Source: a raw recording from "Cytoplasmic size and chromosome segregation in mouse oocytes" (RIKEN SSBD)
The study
The authors artificially halve or double the cytoplasm of mouse oocytes, film them beside controls, and ask whether cytoplasmic size affects the acentrosomal spindle and chromosome behaviour in meiosis I.

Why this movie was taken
It is one of a set of long live recordings made to compare oocytes of different cytoplasmic size. Whether this oocyte was halved, doubled or a control was not recorded, nor was its stage at the first frame. Left panel: confocal fluorescence, maximum projection of 11 planes 4 µm apart; green (EGFP) is probably spindle microtubules and magenta (mCherry) probably chromosomes, both inferred. Right panel: transmitted light, middle plane only. Each field is 53 µm wide (0.119 µm per pixel) and may not show the whole cell. 199 frames, about 5.04 min apart, 0 to 998.3 min; 24 are missing and black. Whole-field jumps are probably microscope re-centring. Images are smoothed, gamma 0.8, with fixed contrast; bleaching is uncorrected. The recording was not chosen for its content.

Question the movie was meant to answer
How do the green and magenta signals change in shape, arrangement and position over the recording, and when?

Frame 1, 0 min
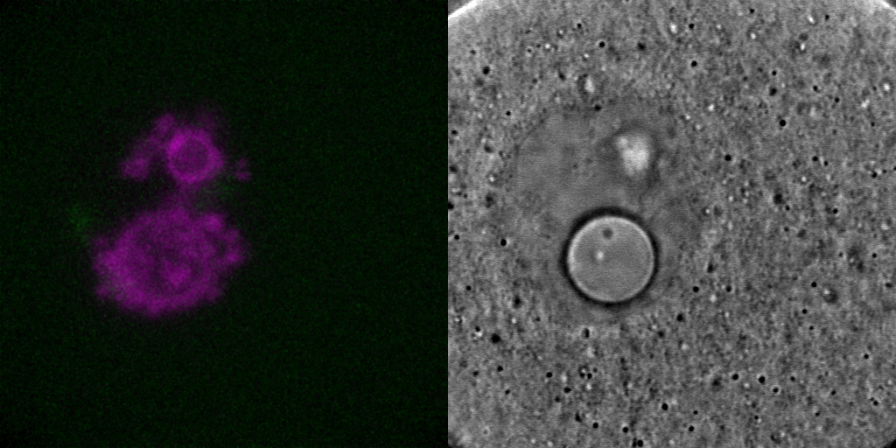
This mouse oocyte is at the germinal-vesicle stage of prophase I, with its nucleus, the germinal vesicle, apparently intact: a smooth, granule-poor area remains distinct from the granular cytoplasm in transmitted light. One frame cannot tell whether it is still arrested or already released to resume meiosis. Inside the nucleus sits a large nucleolus about 10 µm across. The presumed chromatin marker forms a ragged shell around this nucleolus and a tighter ring around a second, smaller one, with clumps nearby. Chromatin wrapped around nucleoli resembles the surrounded-nucleolus state, which in other work marks fully grown, largely transcriptionally silent oocytes able to resume meiosis.

The presumed microtubule marker is almost dark, with only a faint patch near the nuclear edge, perhaps a microtubule-organizing centre. No spindle is present. Similar mouse-oocyte recordings use EGFP-MAP4 for microtubules and H2B-mCherry for chromosomes (PMC7253481), which fits both inferences.

Normally, meiotic resumption activates CDK1, the nuclear envelope breaks down and the nucleolus disperses as the chromosomes condense. Without centrioles, many acentriolar organizing centres and chromosome-driven nucleation build a microtubule mass that becomes bipolar over hours. The spindle then aligns the bivalents, moves to the cortex and segregates homologues into a polar body.

The experiment asks whether cytoplasmic volume alters this assembly, perhaps through the supply of spindle components or dilution of nuclear factors. The cell edge appears only at the field corners, so this oocyte's size class remains uncertain.

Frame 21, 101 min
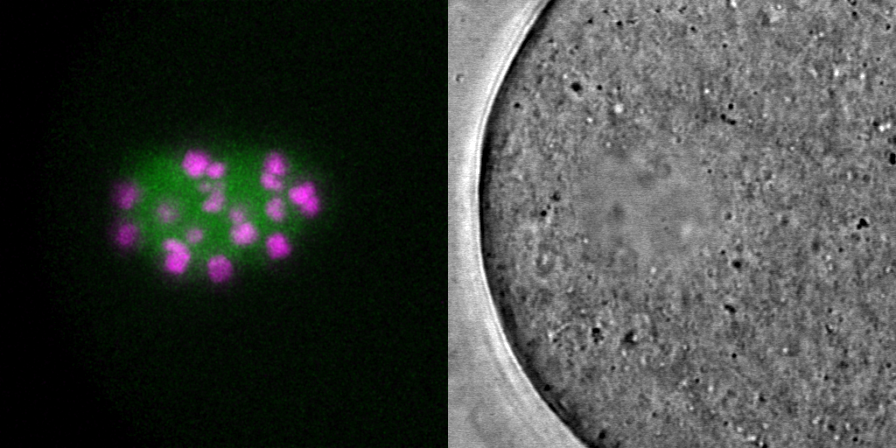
The oocyte has resumed meiosis and is in early prometaphase I, with a microtubule mass but no clear poles. At 10 min the nucleolus is shrinking inside a still distinct nucleus; by 20 min both have gone, so the nuclear envelope has probably broken down between those times. The chromatin draws together into one dense mass about 17 µm long, which by 35 min has opened into two brighter clusters, perhaps inherited from the two nucleoli, with only faint microtubules beside them.

By 50 min, microtubules fill the space among the chromosomes. This probably reflects rising CDK1 activity and Ran-GTP plus organizing centres promoting nucleation. The mass stretches to about 31 µm long at 66–76 min, then shortens to about 25 µm by 86 min; tilting could contribute. Separate chromosomes, probably bivalents, now lie largely around its margin; those seen inside may be above or below it. In other mouse oocytes, they likewise move over the spindle surface before gathering at the equator (PMC12457643). No metaphase plate has formed.

The membrane's curvature suggests a diameter of roughly 70–80 µm, tentatively favouring a control-sized oocyte.

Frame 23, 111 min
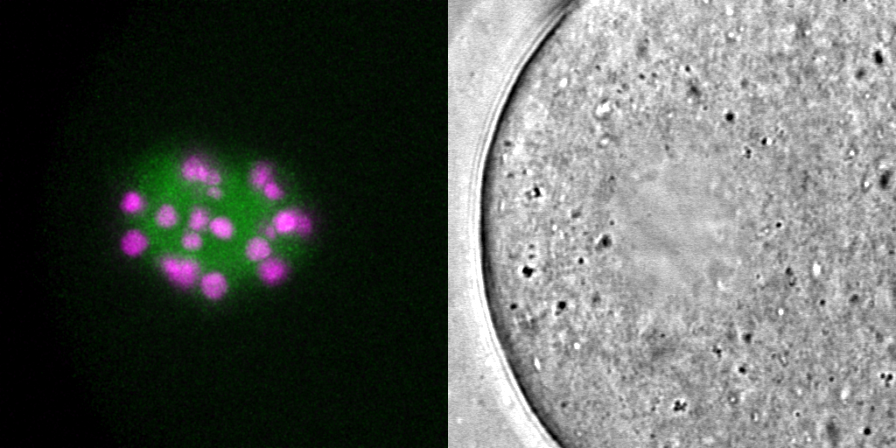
The oocyte remains in prometaphase I. Its chromosomes are still spread over a microtubule ball that has no clear poles, and congression has not visibly begun. Most keep their neighbours and shift by only about 1–2 µm in ten minutes, with no shared direction. This suggests that microtubule attachments or crowding hold them in place, while weak, unbalanced forces from motors and microtubule turnover jostle them.

The chromosome-bearing mass shortens slightly along its long axis, from about 25 to 23 µm, and widens a little across it. That could be rounding before the poles are sorted out, but a small tilt would look the same. Chromosomes on one side look brighter, probably because they moved nearer a sampled plane rather than condensing further.

The microtubule marker is no clearly brighter, so polymer has not obviously increased. In transmitted light, the same region stays smooth and granule-poor, consistent with the assembling spindle excluding larger organelles.

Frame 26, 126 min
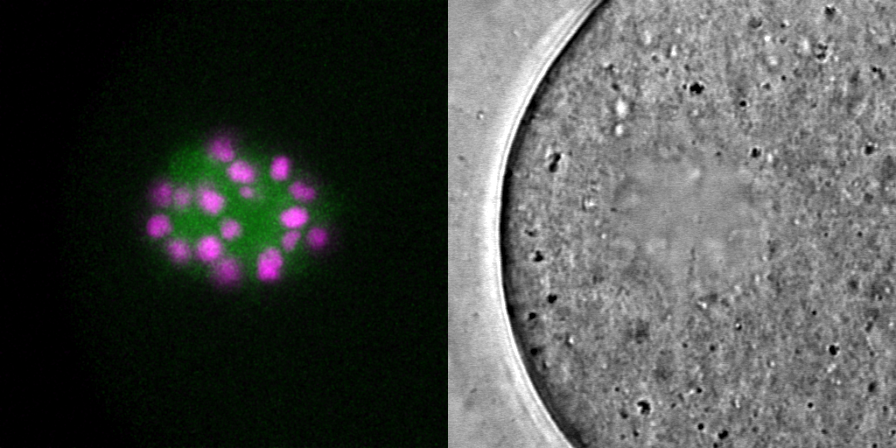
The oocyte remains in prometaphase I, and its chromosomes are becoming more evenly dispersed over the microtubule ball. The clearest change comes by 116 min, when a tight group along one side opens out and its outermost chromosome moves about 2 µm away from the rest; the looser arrangement then persists. Growing microtubules or chromosome-arm motors may be pushing these chromosomes outward, although rotation of the ball could also uncover overlapping ones. About 17 bodies can now be distinguished, close to the 20 bivalents expected in mouse, which strengthens that identification.

The chromosome-bearing mass is now roughly 22 by 19 µm, continuing the slight rounding, but tilt remains possible. A chromosome-poor patch of microtubules persists at one margin; it might be an early pole, but nothing comparable has formed opposite it. There is still no plate.

The ball stays about 10–11 µm from the nearest visible membrane, so there is no sign of cortical migration, which normally follows bipolar spindle assembly.

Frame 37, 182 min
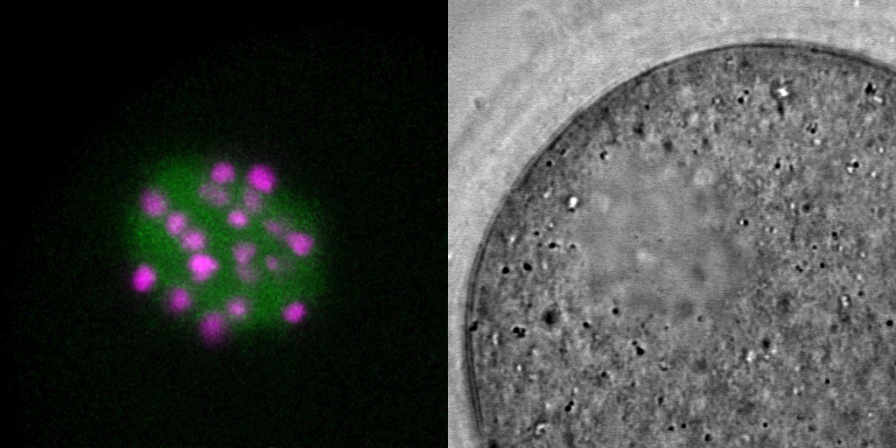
The oocyte remains in prometaphase I, but its spindle is growing and may be starting to acquire an axis. The microtubule mass shortens and narrows until about 141–151 min, when it is nearly round at 18–19 µm, then swells to roughly 24 by 19 µm by 182 min. The area it covers grows by about half, so continued nucleation probably outpaces loss.

At 141–151 min, most chromosomes ring a largely chromosome-free centre. This resembles the belt other mouse oocytes form around the early spindle (PMC12457643), here perhaps seen end-on. By 161 min they again cover the projected ball, so tilt of that belt, or real rearrangement, could explain the change; neighbours cannot be followed reliably.

At 182 min, chromosome-poor microtubules extend beyond the chromosomes on two opposite sides. These may be nascent poles, but neither is focused, and there is no metaphase plate.

The ball's centre comes about 2 µm nearer the visible membrane, to about 20 µm, mostly by 166 min, and its growth narrows the gap further, to about 8 µm. Early drift or cell rotation could explain this; it is not yet clear spindle migration.

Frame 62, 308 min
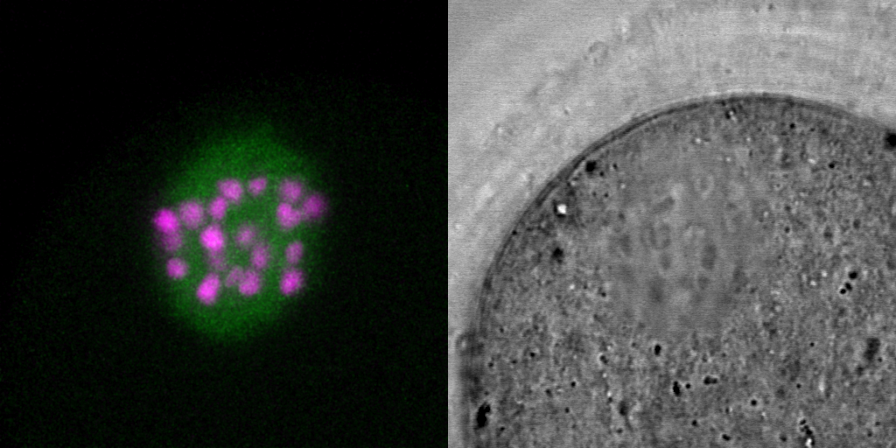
The oocyte is building a bipolar, barrel-shaped spindle, and its chromosomes are gathering into a broad equatorial belt (late prometaphase I). The spindle lengthens to about 26–27 µm by 192–212 min, with chromosome-poor microtubules at both ends, which supports the nascent poles suggested at 182 min. The ends become hard to see at 222 min, when chromosomes cover the projection and the spindle looks only about 23 µm long, then reappear on a new axis, so the spindle has probably turned or tilted rather than lost polarity.

The chromosomes' spread along the axis falls from about 18 µm at 217–222 min to about 15 µm by 237 min, then changes little to 308 min (about 14 µm), when the spindle again measures about 24–26 µm. In other mouse oocytes, kinesin-5 slides antiparallel microtubules to lengthen the round spindle, and chromosomes move over its surface toward the equator (PMC12457643); similar forces probably act here. The broad poles fit acentriolar assembly. The belt is not a tight plate in this view, though a tilted plate would also look broad.

The spindle's centre lies about 15 µm from the visible membrane, against 20 µm until 202 min. Most of this approach comes by 222 min, as the spindle turns, so migration may be starting but cell rotation remains possible.

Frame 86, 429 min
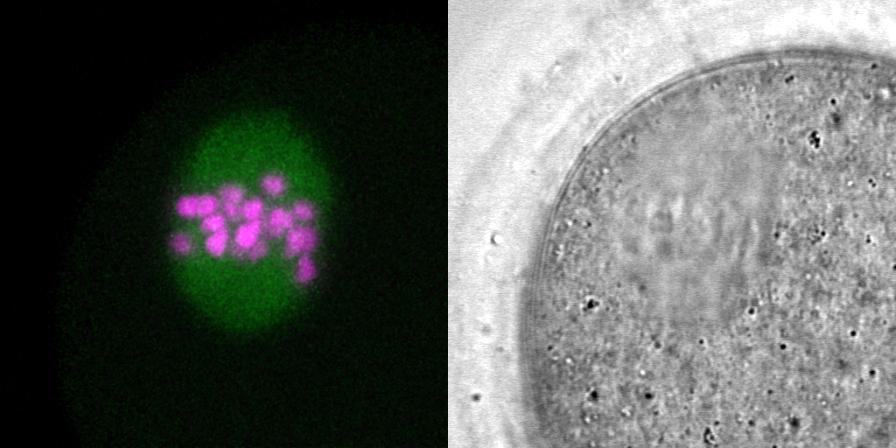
The oocyte has brought its bivalents to the spindle equator, entering a metaphase I-like state by 323–328 min, when the chromosomes form a narrow band about 6 µm thick across a spindle 26–28 µm long. They then seem to scatter at 348–368 min, but the spindle looks shorter (about 23 µm) as the band broadens, and both largely reverse by 378 min, so the plate has probably tilted rather than fallen apart. The broad belt at 308 min may likewise have been partly a tilted plate.

At 429 min the band is still loose, about 9 µm thick, with a few chromosomes off to either side; residual tilt or oscillation of incompletely balanced bivalents could explain this. In transmitted light some chromosomes look stretched along the pole-to-pole axis, as expected if homologues are being pulled toward opposite poles while cohesin holds them together.

No homologues have separated. The spindle's centre stays about 16 µm from the membrane, so the suspected migration has not progressed.

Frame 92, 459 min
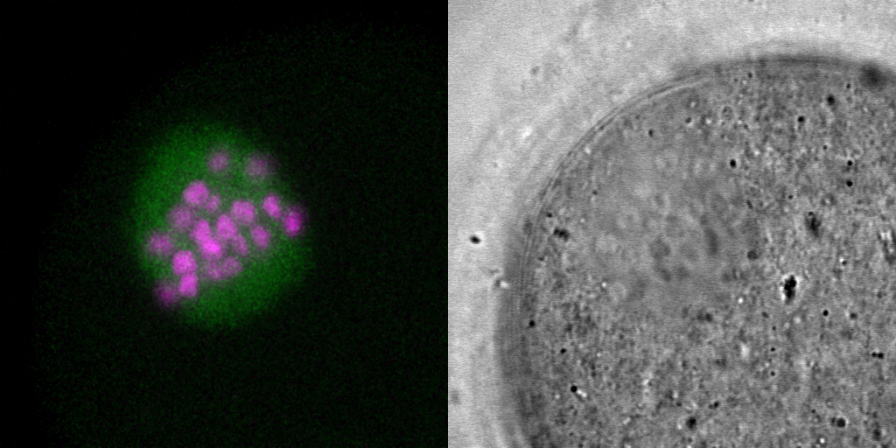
The oocyte remains in a metaphase I-like state, and its spindle is probably turning while its bivalents stay near the equator. The bivalents form a fairly compact band by 444 min, then appear to spread across the spindle by 449–454 min. Several neighbours, including those along one edge, keep their relative positions as the spindle's projected length falls from about 27 to 24 µm, which fits tilting better than lost alignment. Transmitted light supports this: chromosomes elongated along the spindle axis at 439–444 min become rounded or ring-like, as bivalents would look when viewed more end-on.

By 459 min the belt lies obliquely, and one chromosome-poor spindle end points more toward the nearest membrane. Cytoplasmic actin forces could be reorienting the spindle, but whole-cell rotation is equally possible. Its centre is about 15 µm from the membrane, too small a change to establish migration.

About 19 bodies are distinguishable, close to 20 bivalents, with no paired separation; cohesin probably still joins the homologues.

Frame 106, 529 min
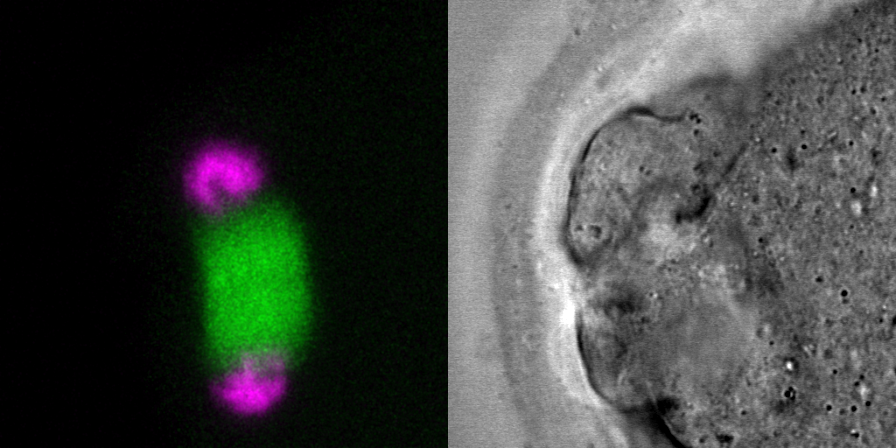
The oocyte has entered anaphase I, separating its homologues into two sets beside the cortex. From 459 to 494 min the bivalents tighten back into a band while the spindle's centre moves from about 14–15 to 10–11 µm from the nearest membrane. One pole then points within about 10° of that membrane and almost touches it in projection. This looks like the pole-first arrival that actin forces drive in other mouse oocytes, although cell rotation could contribute. By 504 min the axis has swung by 15–20° and the band looks broader; about 20 bodies argue for a tilted plate, not early separation.

By 509 min two sets lie about 10 µm apart, so anaphase began within those five minutes, roughly eight hours after nuclear envelope breakdown. Normally, APC/C activation releases separase, which cleaves arm cohesin, while cyclin B loss lowers CDK1 activity. The sets are 16, 21 and 25 µm apart at 514, 519 and 529 min, compacting into dense, partly ring-like masses. Microtubules brighten between them in a column narrowing from about 15 to 12–13 µm. Midzone bundling and sliding probably drive this anaphase B elongation.

The cortex beside the spindle is already folding at 509 min. By 529 min it bulges near both sets with a notch between, probably an early cytokinetic furrow. The larger bulge, which contains the upper set in projection, may become the polar body. The spindle axis now runs obliquely to the cortex.

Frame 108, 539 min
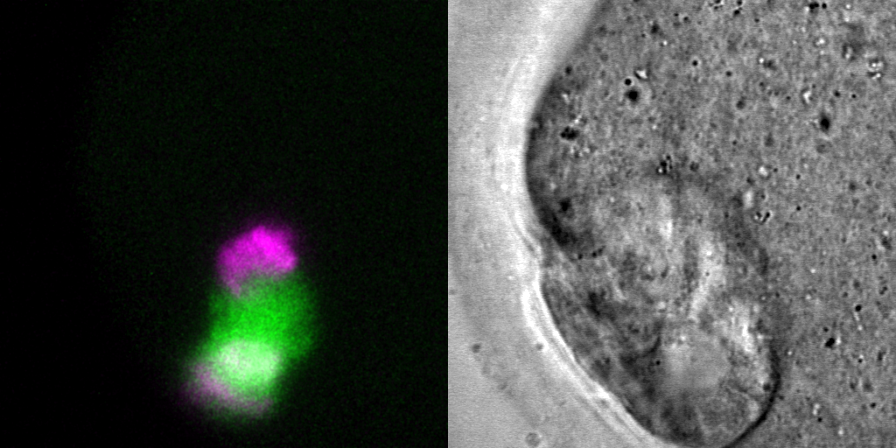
The oocyte is still in anaphase I, and its elongated spindle is probably tilting steeply as the cortex around it remodels. The homologue sets' projected separation drops from about 25 to 20–21 to 14 µm in ten minutes. By 539 min the lower set overlaps the midzone microtubules, as expected when the spindle is viewed more end-on. Real shortening would reverse anaphase B and is less likely, though it cannot be excluded. The dimmer lower set may lie deeper or partly outside the sampled planes.

The microtubule column stays about 12 µm wide, so midzone bundles have not visibly been pinched into a midbody.

In transmitted light, the bulge near the upper set first broadens, then gives way to granular cytoplasm that looks continuous with the oocyte. A rounded domain with a curved inner edge now overlies the spindle, and in projection both homologue sets fall within it. It may be the forming polar body swinging across the oocyte, but this view cannot show which set it holds. Abscission is not evident.

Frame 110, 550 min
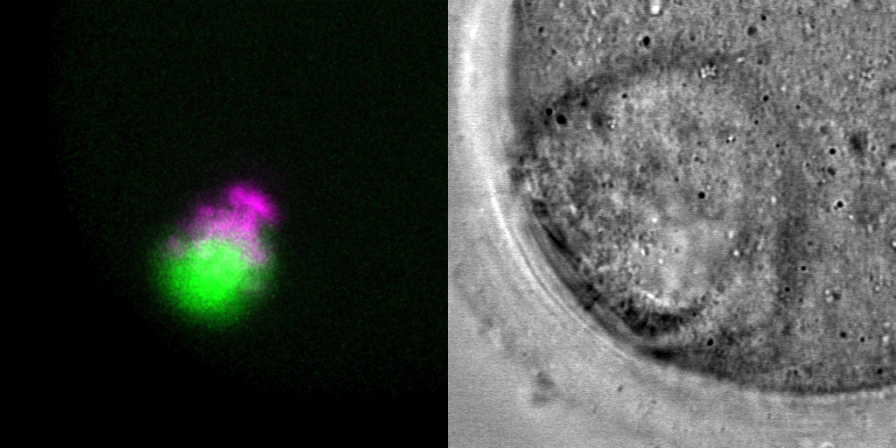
The oocyte remains in anaphase I or is nearing its end, and its outer form and spindle appear to be turning together, so the division is now seen more nearly end-on. By 545 min the lower homologue set overlaps the microtubules and lies only about 7 µm from the upper one in projection. By 550 min the two can no longer be told apart reliably. The notched margin has become smooth, while a roughly 30 µm rounded domain is outlined within the oocyte's silhouette, as expected if a forming polar body now lies above or below the oocyte. This favours rotation over homologues rejoining.

The microtubule column now projects as a rounded mass about 14–15 µm across, probably the midzone viewed along its length. It sits to one side of the visible chromatin rather than between two sets, so the spindle may be bent, or one set may lie partly outside the sampled planes. Further elongation, midzone constriction and abscission cannot be judged from this view.

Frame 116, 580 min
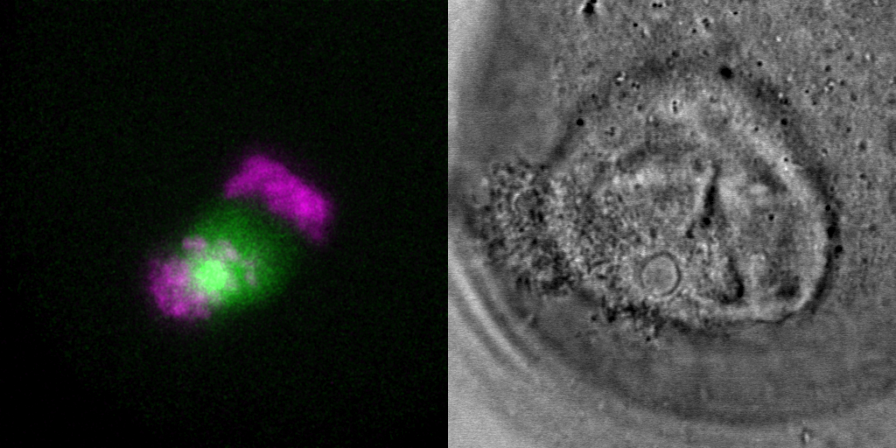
The oocyte is now probably late in cytokinesis, with its contractile ring squeezing the midzone microtubules into a midbody. A broad microtubule mass persists until about 570 min, then gives way to fainter signal around a bright focus roughly 4 µm wide. In transmitted light, a rounded clear area about 8 µm across at 555 min has become a sharp 5 µm ring by 575–580 min, exactly over that focus. This fits actomyosin constriction seen end-on, although the ring lies nearer one chromatin set than midway, and a vesicle or change of plane is possible.

The homologue sets become distinguishable from 565 min and lie about 15 µm apart by 580 min, supporting rotation over rejoining. One remains a compact bar; the other appears looser, with separate chromosomes around the focus.

A sharply bounded, folded domain about 31–34 µm wide probably marks an unusually large polar body or its contact with the oocyte. Abscission cannot be judged.

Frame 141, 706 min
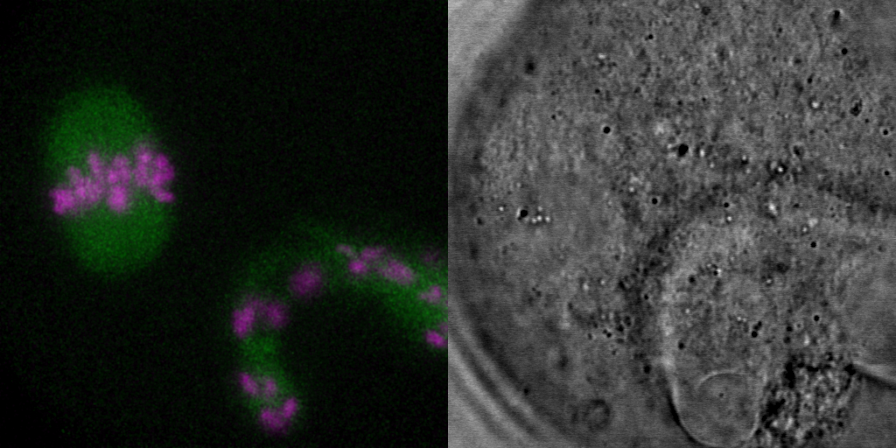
The oocyte has finished meiosis I and gone straight into meiosis II without rebuilding a nucleus, and it now holds a metaphase II-like spindle. At 585–590 min the midzone microtubules form a cone that runs from the compact chromosome set to the bright focus beside the other set, which supports a midbody. By 595 min the focus has gone and by 600 min a dark gap divides the microtubules, so the midzone bridge has probably been lost, though abscission itself is not shown. The compact set lies inside the large polar body.

The retained chromosomes spread over a new microtubule mass at 600 min and remain scattered at 620 min. The spindle then lies mostly outside the field; a band is partly visible by 676 min and clear by 686 min. At 706 min the barrel is about 23 by 15 µm, roughly parallel to nearby cortex. CDK1 probably rebounded quickly; in mouse, Emi2 then holds this arrest until fertilization.

The polar body's set loosens by 615 min into clusters strung along a curved microtubule band, and it has formed no plate by 706 min. A sharply bordered round lobe roughly 17–20 µm across appears in the polar body from about 620 min and loses its border by 676 min. Such changing lobes suggest weakly controlled cortical contractility, and the bent shape may prevent bipolar organization.

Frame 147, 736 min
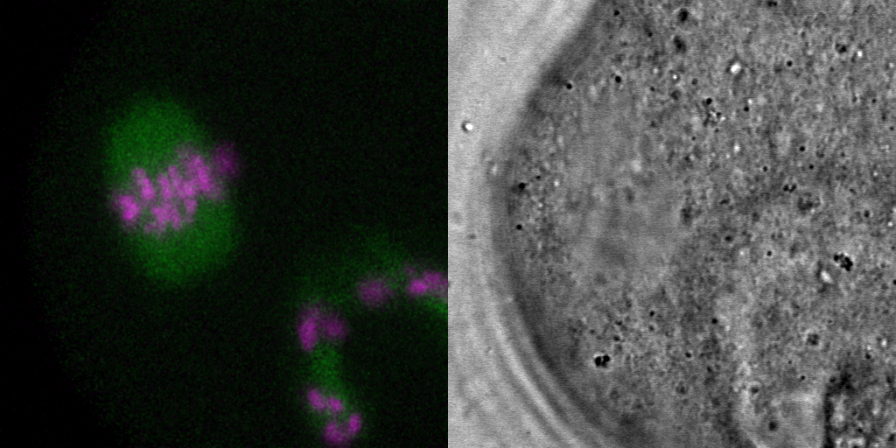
The oocyte is holding a metaphase II-like state: its spindle stays about 23 µm long and no chromatids separate, consistent with Emi2-maintained arrest, though 30 minutes is too short to prove it. The plate forms a narrow, bent band about 5 µm thick at 716 min, opens into a partly ring-like outline at 721 min and looks 8–9 µm thick at 726–736 min. A modest tilt of a 15 µm-wide disc would show its face this way while barely shortening the projected spindle. Small chromosome oscillations could contribute. By 736 min the spindle has also turned slightly, but keeps its distance from the polar-body chromosomes, so it has not travelled through the cytoplasm.

The polar body's chromosomes remain clustered along the same microtubule arc without aligning. A sharp ring in its lower lobe widens from about 8 to 9–10 µm between 711 and 716 min, then vanishes by 721 min, perhaps a transient bleb or membrane infolding, although a focal shift could also explain it.

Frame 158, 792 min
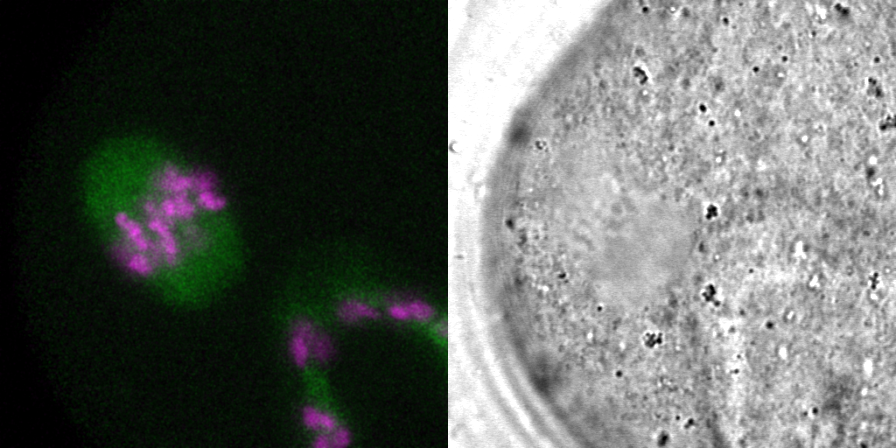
The oocyte is still holding metaphase II: its chromosomes remain near the equator and no chromatid sets separate. More than 100 minutes have now passed since a plate was first seen, which strengthens the case for Emi2-maintained arrest, although a slow metaphase is still possible. The spindle keeps a size of about 24 by 15 µm, probably because microtubule growth and loss balance.

The plate stays loose, about 8–9 µm thick. By 781–792 min several chromosomes lie stretched parallel to the spindle axis, as expected if sister kinetochores are pulled toward opposite poles while centromeric cohesin holds them. The longest may be two overlapping chromosomes.

The spindle turns in one direction by a net 25° or so, about half of it by 756 min, and now lies more obliquely to the nearby cortex. Its centre stays about 22 µm from the nearest polar-body chromosomes, whose direction from it barely changes after 741 min, so the spindle probably pivots within the cytoplasm, perhaps driven by actin flow. Tilting could contribute.

The polar body's chromosomes still sit in clusters along their bent microtubule arc, with no plate.

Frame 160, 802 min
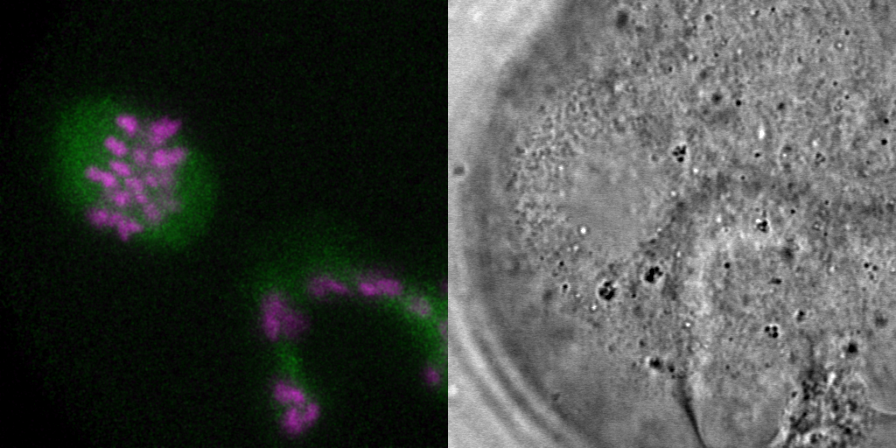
The oocyte is still holding metaphase II. Its spindle is probably tilting, so the plate shows more of its face and about 17–18 separate chromosomes can be distinguished, close to the 20 expected. From 792 to 802 min the chromosome array broadens along the spindle axis from about 9 to 12 µm, with the change already visible at 797 min, while the spindle's projected length falls only slightly, by about 6%. An extra tilt of roughly 20° could produce both, whereas anaphase II should leave two sets with a gap between them. Some real loosening of alignment remains possible.

The spindle also turns about 15° further in projection, in the same direction as before, and shifts about 2 µm relative to the polar body's chromosomes. A slight roll of the whole cell could explain the shift and the tilt, as could actin-driven movement of the spindle.

The polar body's chromosomes keep their clustered arc. Its folded border looks sharper, but the transmitted-light focus has changed, so this need not be new cortical remodelling.

